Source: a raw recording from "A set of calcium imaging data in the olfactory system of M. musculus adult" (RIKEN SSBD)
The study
The collection images calcium in vivo by two-photon microscopy at several stages of the adult mouse olfactory system (sensory neurons, their axon terminals in glomeruli, mitral/tufted cells), to compare activity during nasal airflow and during odors at several dilutions.

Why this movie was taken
It is one trial of many, with benzaldehyde 1:100 (inferred from the label 'Bz100') given for 12 s to a living, tracheotomized mouse under artificial sniffing, one cycle per 0.6 s (inferred). GCaMP3 reports calcium in olfactory bulb mitral/tufted cells, inferred to be dendrites in glomeruli. Both panels show the same 509 x 24 µm strip, 0.66 µm per displayed pixel. Top: fluorescence in gray, lightly smoothed. Bottom: dF/F against the mean of 48-53 s, blurred by 4 µm: black no change, red +30%, yellow +80%, white +150% or more, blue -25%, cyan -50%. There are 264 frames, 0.106 s apart, each the mean of 3 scans, covering 48.0-75.9 s of an 81 s recording. Stimulus times were not recorded; onset near 55 s is inferred from sampled trials of the series. Motion and bleaching are uncorrected, and the detector offset is not subtracted. No outlines or labels mark individual glomeruli or cells.

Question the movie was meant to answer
Does the calcium signal along the strip change around the odor exposure and, if so, where, when, in which direction, and with any relation to the sniff cycle?

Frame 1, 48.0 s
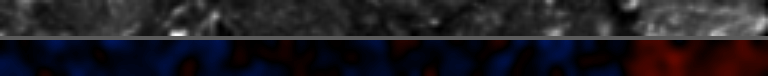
Mitral and tufted cells, the output neurons of the olfactory bulb, each normally send a primary dendrite into a single glomerulus. There, axons of sensory neurons sharing one odorant receptor release glutamate onto the tuft, and periglomerular and short-axon cells shape the response through inhibition. GCaMP3 reports the resulting calcium entry, probably through voltage-gated channels and NMDA receptors. Its slow decay will blunt, but need not erase, the 0.6 s sniff cycle. Because the trachea is cannulated, airflow through the nose is imposed independently of breathing. In other work, odorless nasal airflow alone gave some mitral/tufted cells a respiration-like rhythm, attributed to mechanosensitive sensory neurons [PMC3027679], so glomeruli can follow sniffing without odor. The experiment asks how benzaldehyde alters that ongoing activity, by excitation, suppression or a change in sniff coupling.

Odor onset is inferred to be about 7 s away, yet the neuropil is not uniformly quiet. At one end of the strip, beyond a dark gap that may be a vessel or glomerular border, a bright textured territory about 90 µm wide, plausibly one glomerulus, sits about 6% above its own pre-odor mean, with patches near 10%. The remaining neuropil lies near or slightly below its mean. This suggests local spontaneous or airflow-driven input, though one frame cannot establish sniff locking.

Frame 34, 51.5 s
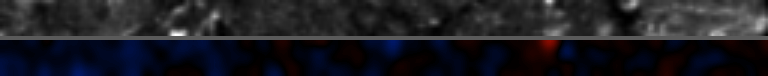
Airflow alone is already pacing the dendrites at the far end of the strip. Their calcium rises and falls by about 6% either side of its mean once every 0.6 s, the imposed sniff period, across some 90 µm of neuropil, and the dark wedge beside it swings by about 5% in step. Mechanosensitive sensory axons could supply this odor-free drive. Sideways tissue movement at the sniff rate is far below 0.1 µm, so it is a poor explanation, although movement in depth is harder to exclude. The territories between the wedge and the gap follow the same beat by only 1-2%, so airflow coupling is glomerulus-specific.

Beyond the dark gap, calcium behaves differently. Its 48.0 s elevation is gone by 48.2 s, it briefly touches +3-4% near 49.0 s, dips to about -9% at 51.2 s and is back at its mean by 51.5 s. These slow, barely sniff-locked swings look like irregular input shared across one glomerulus.

A spot roughly 10 µm wide near the bright puncta before the gap rises to about 18% around 51.5 s and lasts some 0.6 s. This may be local dendritic activity, but beside a bright structure it could also be tissue motion.

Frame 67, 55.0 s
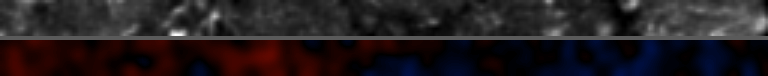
Two kinds of odor-free activity continue side by side: a sniff-paced rhythm at the far end and slower, irregular drift of calcium beyond the dark gap. Far-end dendrites peak near 53.1, 53.7, 54.3 and 54.9 s, one sniff apart. Most peaks reach about 10%; the 54.3 s one reaches 16% and stops near the dark wedge about 150 µm in, plausibly a glomerular border. Airflow therefore triggers every pulse and only its size varies.

Beyond the gap, calcium stays 5-9% above its mean from about 52.2 to 52.9 s, longer than a sniff, then drifts below it, to -8% near 54.7 s. Apparent alternation between the two ends is therefore a steady rhythm meeting a slower fluctuation, and needs no mutual inhibition.

Neuropil just past the wedge, nearly flat until now, rises to about 10% at 54.8-54.9 s and eases to 5-6% by 55.0 s. That is small enough to be a spontaneous burst, so it is not yet evidence of a benzaldehyde response. The small spot seen at 51.5 s did not persist.

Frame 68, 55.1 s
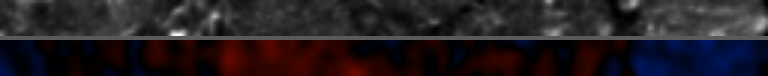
The dendrites show no clear odor response in this 0.1 s step, although benzaldehyde onset is inferred to be near now. The far end falls from about 4% above its mean to its mean, which is simply the downstroke of its airflow-driven sniff rhythm. Neuropil past the dark wedge holds a small elevation, about 7% on average with patches near 10%, and the territory before the gap is only about 2% above its mean.

Beyond the gap, the glomerulus-like territory slips from about -2% to -6% across its width. A glomerulus-wide loss of input or inhibition could do this, but the size is within its earlier swings and a single step of this size may be partly noise. Fine structure shows no sideways shift. Persistence over the next sniffs should show whether the small rise past the wedge is the start of anything.

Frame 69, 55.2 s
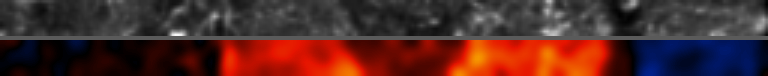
Mitral and tufted dendrites in two separate territories are now strongly excited, probably by the first odor-laden sniff. A territory about 105 µm wide and ending near the dark gap jumps in 0.1 s from about 2% to nearly 40% above its mean. Past the dark wedge, another about 95 µm wide climbs from 7% to about 27%. A weaker band between them reaches about 14% and the far end stays near baseline, so these are plausibly two glomeruli whose receptors bind benzaldehyde.

A rise this fast suggests synchronous glutamate release from many sensory axons, with calcium entering as the dendrites depolarize. It exceeds every earlier event here, and fine structure brightens in place, making motion unlikely. Three repeat trials in this field begin the same way within about 0.3 s, so a chance airflow burst is improbable. Whether the small 55.1 s elevation past the wedge was its leading edge is unclear.

Beyond the gap, calcium sits about 8% low, no lower than its spontaneous dips. Because it was already slipping before the strong excitation, lateral inhibition from these glomeruli cannot readily explain its start.

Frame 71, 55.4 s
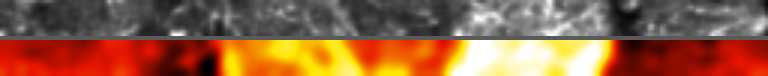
The presumed benzaldehyde response is growing and spreading, with each territory recruited at its own strength and latency. Dendrites before the dark gap climb almost evenly across their territory, from nearly 40% to about 130% above their mean in 0.2 s, with parts at the display limit. Those past the wedge reach about 70%, gaining less in the second step. Unequal receptor affinity or axon input could explain this; feedback inhibition might also contribute to the slowing.

The weaker band between them rises to nearly 50%, perhaps partly from overlapping or out-of-focus processes. The far end and the territory beyond the gap start about 0.2 s later, reaching roughly 27% and 20%. That lag, a third of a sniff, recurs in three repeat trials, so it probably reflects weaker or slower sensory drive, not chance. Beyond the gap the rise is strongest away from the border, so light spilling from the bright neighbor is a poor explanation. Both late rises exceed anything these territories did before odor (about 16% and 9%), which makes airflow alone unlikely. Beyond the gap the start from below baseline shows no sustained odor suppression.

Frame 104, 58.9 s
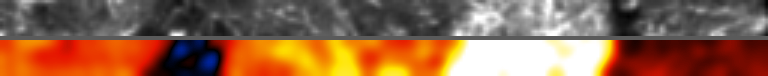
Benzaldehyde now drives every main territory in pulses, one per 0.6 s sniff, through about six cycles. Each inhalation probably brings fresh odor to the receptors, and calcium only partly clears before the next. The territory before the gap passes +150% by about 55.5 s and stays near or above the display limit; its unsaturated fluorescence peaks at 56.1 s and its sniff peaks have slipped by about 12% by 59 s. Past the wedge, pulses reach 75-80% with troughs near 50%. At the far end they reach 76% at 56.2 s and about 60% by 58.5 s. Adaptation or growing inhibition could explain these declines.

Beyond the gap the response is small but deeply modulated and does not stop: a 57% peak on the second sniff is followed by peaks of 29-39% and troughs near 10% on every later one. The strong early pulse recurs in repeat trials. Dendrites past the wedge and before the gap peak nearly 0.1 s earlier than those at the two ends, so territories differ in sniff timing.

Inside the wedge, calcium first rises about 13%, then patches sink gradually to about -10 to -15% as fine processes along its edge fade. Inhibition, vessel dilation or a slow focus shift could each cause this.

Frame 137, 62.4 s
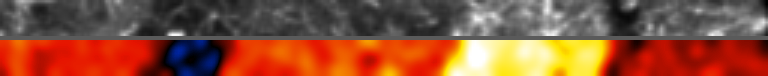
The most strongly driven dendrites are losing calcium while odor is, by the inferred timing, still present, so their response is probably adapting; each sniff still adds a pulse. In the territory before the gap, unsaturated fluorescence shows the decline is continuous: sniff peaks fall about 20% between 59.0 and 62.1 s and are then some 30% below the 56.1 s maximum. With the map leaving its limit, calcium swings between about 105-110% and 135% by 62.4 s. A patch on its side away from the gap remains highest. Past the wedge, pulses run between roughly 35-40% and 55-65%; at the far end, peaks ease from about 59% to 54%.

Beyond the gap, pulses instead grow, from peaks near 29% to about 46%, so bleaching or a fall in odor delivery is a poor explanation. In other work, prolonged odor adapts sensory neurons [PMC4585128], bulb output can adapt more than its input [PMC8474650], and dopamine reduces glutamate release from sensory axons [PMC7304284]; any could operate here.

The wedge patches stay near -10 to -15%, with the strip between them also sinking by 61.3 s. Inhibition, vessel dilation or a focus shift remain possible.

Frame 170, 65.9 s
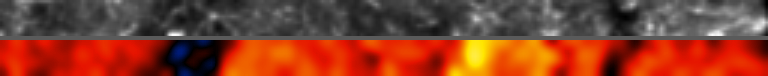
The most responsive dendrites keep adapting sniff by sniff. In the territory before the gap, calcium peaks fall from about 134% at 62.6 s to 75% at 65.6 s, and troughs from about 105% to 50% by 65.9 s. The run-down takes seconds, slower than GCaMP3's usual decay, so each inhalation is probably delivering less input. Past the wedge, pulses still peak near 60-65%, and beyond the gap they hold at 45-51% with troughs near 20-25%. Such steady neighbors make uniform bleaching or falling odor unlikely; territory-specific adaptation or inhibition fits better. The far end eases from peaks of about 50% to 39%.

The decline before the gap is uneven: at 65.9 s about 35 µm beside the gap is near 37%, while the patch on the opposite side keeps about 75%. The territory may therefore contain differently driven dendrites, or even two glomeruli.

Inside the wedge, the dip shrinks as its central strip returns to baseline. Tissue there has by now drifted sideways by about 1 µm, so movement competes with reversible inhibition or a blood-volume change as its cause.

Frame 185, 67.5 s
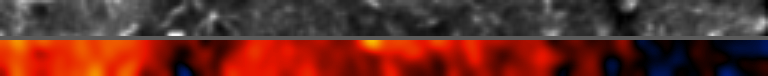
The odor drive has probably ended: sniff-paced pulses stop in the territories on both sides of the gap as the inferred 12 s exposure finishes. The last two pulses come at 66.2-66.3 s and 66.9 s, one sniff apart, with peaks of about 80% and 67% before the gap and about 50% beyond it. The last is some 11.7 s after the response began, and the pulse due near 67.5 s does not appear.

After 67.0 s, calcium before the gap falls from about 58% to 17% by 67.5 s. Past the wedge it eases from about 57% to 28%; beyond the gap it drops from 52% to its mean. A collapse with this time course is what lost input followed by calcium clearance and GCaMP3 unbinding would give, so added inhibition is not required.

Far-end dendrites instead climb once more, from 33% to 45% at 67.4 s. The step is about the size of their airflow-driven pulses before odor, so airflow riding on a slowly decaying odor response could explain it; slower odor clearance is another possibility. Their opposite change argues against a uniform focus shift.

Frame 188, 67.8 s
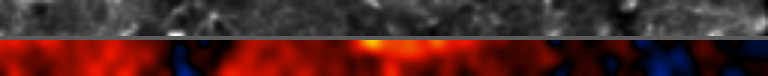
Far-end dendrites now lose calcium too, from about 40% to 20% above their mean, mostly by 67.7 s. Their late rise was therefore one more sniff pulse, and a release from inhibition would have to be equally short-lived. A drop this fast is near the limit of GCaMP3's usual decay, so some movement may contribute.

No other territory shows a new rise, although more than a full sniff has passed since the last shared pulse at 66.9 s. This strengthens the case that odor drive has ended. Past the wedge, calcium slips to just under 20%, and in the territory before the gap to about 9%, with the side beside the gap close to baseline.

A roughly 60 µm patch on the side away from the gap holds at about 35%, with a bright spot near 55%, while neuropil beside it in the same band keeps falling. Persistent firing or slower input decay could explain this. However, tissue here has drifted about 1.4 µm and a bright process now occupies the patch that was faint before odor, so movement is at least as likely. Beyond the gap, calcium stays at or just below its mean, as absent input would predict.

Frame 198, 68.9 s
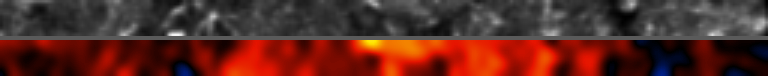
Dendrites in the territory before the gap are excited again about 2 s after their last odor pulse. They sit near 6-8% above their mean through 68.7 s, having missed about three sniffs, then climb to about 27% by 68.9 s, and to 35-40% in places, across roughly 105 µm. Fine processes brighten in place and the rise largely stops at the gap, so input to one glomerulus fits better than movement. Three repeat trials restart at the same moment, within about 0.2 s, which makes spontaneous firing unlikely. Residual odor, recovery of adapted sensory axons and release from inhibition remain possible; with one frame, persistence is untested.

The neighboring patch brightens only slightly, to about 40%.

Far-end dendrites keep their sniff rhythm while their odor response drains away: peaks come at 68.05 s (30%) and 68.6 s (20%), one sniff apart, on a falling baseline. Airflow-driven input therefore outlasts the odor here. Beyond the gap, dendrites stay within a few percent of their mean.

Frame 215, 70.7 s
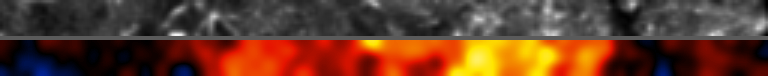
Dendrites in the territory before the gap are being re-excited in mounting, sniff-paced pulses, so the 68.9 s rise was the start of a rebound, not an isolated burst. Peaks of about 30, 36, 54 and 64% come at 69.0, 69.5, 70.2 and 70.7 s, and calcium sums because GCaMP3 decays only partly between them. Their timing is new: measured against the wedge's steady airflow rhythm, the peaks fall nearly 0.3 s later in the sniff than they did during odor, almost half a cycle. The same shift appears in three repeat trials. A different drive, such as odor released on the opposite airflow stroke, or weak and therefore late input, could produce it; inhibition on the earlier phase is another guess.

The rebound is strongest in the territory benzaldehyde drove hardest, and airflow alone drove nothing comparable there before odor. Past the wedge, calcium creeps from about 20% to 30%; far-end dendrites settle to baseline with ripples of a few percent, and those beyond the gap stay near theirs.

The neighboring patch stays near 40% with only a faint ripple. An elevation this steady could be a lasting tissue shift as readily as firing.

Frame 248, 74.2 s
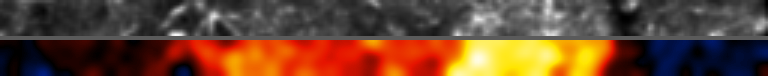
Dendrites in the territory before the gap have moved from rebound to strong, sustained re-excitation. Calcium averages about 75% at 71.3 s and its sniff peaks climb to about 85% by 72.5 s and 88% by 74.2 s; the side away from the gap reaches about 110% and the side toward it stays near 60-70%. Each sniff still adds a pulse of roughly 15% from trough to peak, in the same delayed phase as the first rebound pulses. Input must recur for seconds, since GCaMP3 decay alone could not hold this level. Lingering benzaldehyde acting on sensory axons that have recovered from adaptation is one guess; a network after-response is another. In other work, mitral/tufted dendrites show odor-offset activity lasting seconds, attributed tentatively to release from inhibition, but mostly in glomeruli the odor had not excited [PMC13066794], unlike here.

Past the wedge, dendrites climb slowly to about 40% with little pulsing, as persistent drive or a slow focus shift would allow. Beyond the gap, calcium slips from about 7% to about 4% below its mean. Lateral inhibition could contribute, but the drop is no larger than pre-odor fluctuations and lags the rebound.

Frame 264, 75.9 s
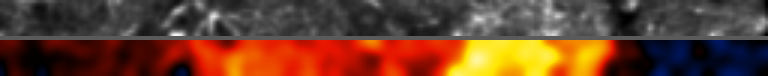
Dendrites in the territory before the gap hold a strong plateau to the end of the movie, about 9 s after the apparent odor offset, and the plateau is still built from sniff pulses. Calcium swings between roughly 75 and 92% every 0.6 s, with the side toward the gap near 60-70%, and the pulses keep their late phase, nearly half a cycle from those during odor. So the drive is still gated by airflow, not a continuous discharge. Lingering odor or a network after-response remain guesses. Past the wedge, dendrites stay near 35-40% with little sniff modulation; a focus shift could contribute to such steady levels.

Far-end dendrites instead return to the rhythm they had before odor: highs near 74.2, 74.7, 75.3 and 75.9 s, one sniff apart, around baseline. Their pulses, about 4% either side of the mean, are roughly a third smaller than before odor, as also in three repeat trials. Residual adaptation or inhibition could weaken this airflow coupling.

Beyond the gap, calcium sinks to about -8% at 74.5 s, reaches +3% at 75.2 s, then slips again. Because its neighbor stayed active throughout, the steady lateral inhibition raised earlier is less likely.

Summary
Mitral and tufted dendrites receive glutamate from receptor-matched sensory axons within glomeruli, where local inhibitory circuits shape their response; GCaMP3 reports the resulting calcium entry. Before odor, far-end dendrites already pulsed by about 6% either side of their mean with every 0.6 s sniff, probably driven by airflow, while calcium beyond the dark gap drifted slowly and irregularly. From 55.2 s, near the inferred onset, calcium rose past the dark wedge and before the gap, then about 0.2 s later at the two ends. The territory before the gap exceeded +150% by about 55.5 s and peaked at 56.1 s; the others peaked at about 55-80%. All pulsed with each sniff. The strongest response then ran down steadily, while pulses beyond the gap persisted at 30-50%. Odor-paced pulses stopped after 66.9 s, as expected for a 12 s exposure. From 68.9 s the territory before the gap re-excited, in sniff pulses shifted by nearly half a cycle, and held about 75-90% to 75.9 s. Adaptation or inhibition could explain the decline; the rebound's cause is unknown.

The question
Largely answered. Calcium increases across most of the strip from 55.2 s, most strongly before the gap, with smaller rises past the wedge, at the far end and beyond the gap. Activity is clearly coupled to the sniff cycle: a 1.67 Hz rhythm runs through the far end before, during and after odor, appears strongly in the other territories during odor, and paces the rebound. Territories past the wedge and before the gap peak nearly 0.1 s earlier in the sniff than the two ends. Three repeat trials show the same onset order, offset and rebound, so chance bursts are unlikely. The only fall is in patches inside the wedge, to roughly -10 to -15%; these coincide with fading fine processes and about 1 µm of slow drift, so movement competes with suppression. Unrecorded stimulus and sniff times, and no clean-air trial here, limit firm attribution to benzaldehyde.

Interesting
1. Delayed re-excitation is strongest in the territory before the gap (68.9-75.9 s), after about three missed sniffs, and its pulses fall nearly 0.3 s later in the sniff than those during odor. It could reflect lingering odor reaching axons on the other airflow stroke, weak and late input, or a network after-response. I am confident of the rise and the shift, which recur in three repeat trials, and unsure of the cause. Simultaneous axon imaging and a photoionization odor monitor would separate these.

2. Adaptation differs between neighbors. Before the gap, pulses ran down from 56.1 s onward, whereas beyond it they held or grew (peaks 29% at 59 s, about 50% at 66 s) until odor ended. That argues against falling odor delivery and for territory-specific adaptation or inhibition. Confidence in the difference is high, in the mechanism low. Axon imaging at several dilutions, then local GABA-receptor block, would test it.

3. A roughly 60 µm patch beside the strongest territory kept about 35-45% elevation from 67.8 to 70.7 s with only a faint ripple. It could contain differently driven dendrites, but about 1.4 µm of drift brought a bright process into view there, so confidence in a neural cause is low. Volumetric imaging with a calcium-independent red marker would test this.

